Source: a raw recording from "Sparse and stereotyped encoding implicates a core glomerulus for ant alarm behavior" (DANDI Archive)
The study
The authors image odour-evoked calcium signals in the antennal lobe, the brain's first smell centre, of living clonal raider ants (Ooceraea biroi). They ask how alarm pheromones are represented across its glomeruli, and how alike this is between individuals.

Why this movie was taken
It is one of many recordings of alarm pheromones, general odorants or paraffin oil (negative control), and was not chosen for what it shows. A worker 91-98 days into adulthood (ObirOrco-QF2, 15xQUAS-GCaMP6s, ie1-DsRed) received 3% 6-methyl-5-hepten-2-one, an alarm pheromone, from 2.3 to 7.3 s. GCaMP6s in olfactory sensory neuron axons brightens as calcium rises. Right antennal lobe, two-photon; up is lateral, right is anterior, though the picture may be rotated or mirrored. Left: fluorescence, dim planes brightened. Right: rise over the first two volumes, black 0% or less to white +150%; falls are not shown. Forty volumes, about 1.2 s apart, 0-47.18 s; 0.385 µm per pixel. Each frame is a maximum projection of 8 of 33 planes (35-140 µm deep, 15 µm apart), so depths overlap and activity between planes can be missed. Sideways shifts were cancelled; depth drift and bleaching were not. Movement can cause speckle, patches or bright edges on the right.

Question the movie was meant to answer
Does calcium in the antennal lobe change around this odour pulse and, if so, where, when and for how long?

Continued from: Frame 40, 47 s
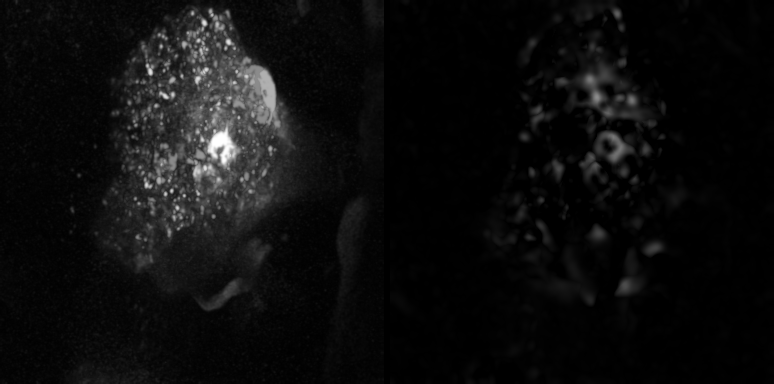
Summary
Olfactory sensory neurons carry odour signals from the antenna into the antennal lobe, where GCaMP6s in their axons brightens as calcium enters. At 0 s the lobe was at rest. Alarm pheromone arrived from 2.3 to 7.3 s. By 5 s one small posterolateral patch, about 9 by 6 µm and so probably a single glomerulus, had risen by about 40%. It held that level to 8 s, fell to half by about 11 s and was near rest by 16 to 17 s. Lingering vapour and slow calcium clearance could shape that tail. A double-lobed patch anterior to it also rose at 4–5 s, but it rose and fell again with later movement, so it is a weaker candidate.

The brain also moved repeatedly. Tissue medial to the lobe bent, straightened and re-formed near 2, 7–8, 12–13, 17, 21, 25 and 28–30 s and until the end, staying displaced for longest at 40–42 s. Most later rises, including the central ring and its neighbour, changed with this movement, so I found no convincing new response after the pulse.

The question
This movie answers the question largely yes. Calcium probably rose in one posterolateral glomerulus, beginning between about 4 and 5 s, staying high until just after the pulse and fading over the next 8 seconds or so. In a second 3% recording from this same ant, a patch at the matching place appears at the same time and decays along nearly the same course, whereas the anterior patch does not return. A 12% recording, shaken at odour onset, shows only a weak flicker there, and two other ants given 3% show no clear equivalent, so its reliability is unsettled. I saw no paraffin oil control. Sparse recruitment fits reports that other alarm pheromones activate only a few of this ant's roughly 500 glomeruli (PMC11265976), but falls are not shown, planes are 15 µm apart, and movement could hide weak responses.

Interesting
First, the brain is displaced repeatedly, with a slight shift already visible before the odour. An internal pump, such as gut or haemolymph movement, could drive it. I am confident of movement but unsure of its source or rhythm, since sampling every 1.2 s may disguise a faster one. Fast single-plane imaging with simultaneous filming of the abdomen and mouthparts would test this.

Second, the lobe seems to deform unevenly: at 36 s the central ring breaks up while medial patches persist. Tracheae or nerves might tether some regions. I am moderately sure; closely spaced planes with a structural label, registered non-rigidly, could map it.

Third, the resting lobe holds many bright puncta and a very bright central structure with a dark core. These could be dense GCaMP6s in axons, DsRed bleed-through, or autofluorescent deposits, perhaps accumulating with age in this older worker. I can't distinguish them; spectral imaging of young, old and non-transgenic ants, with synapse staining, would.

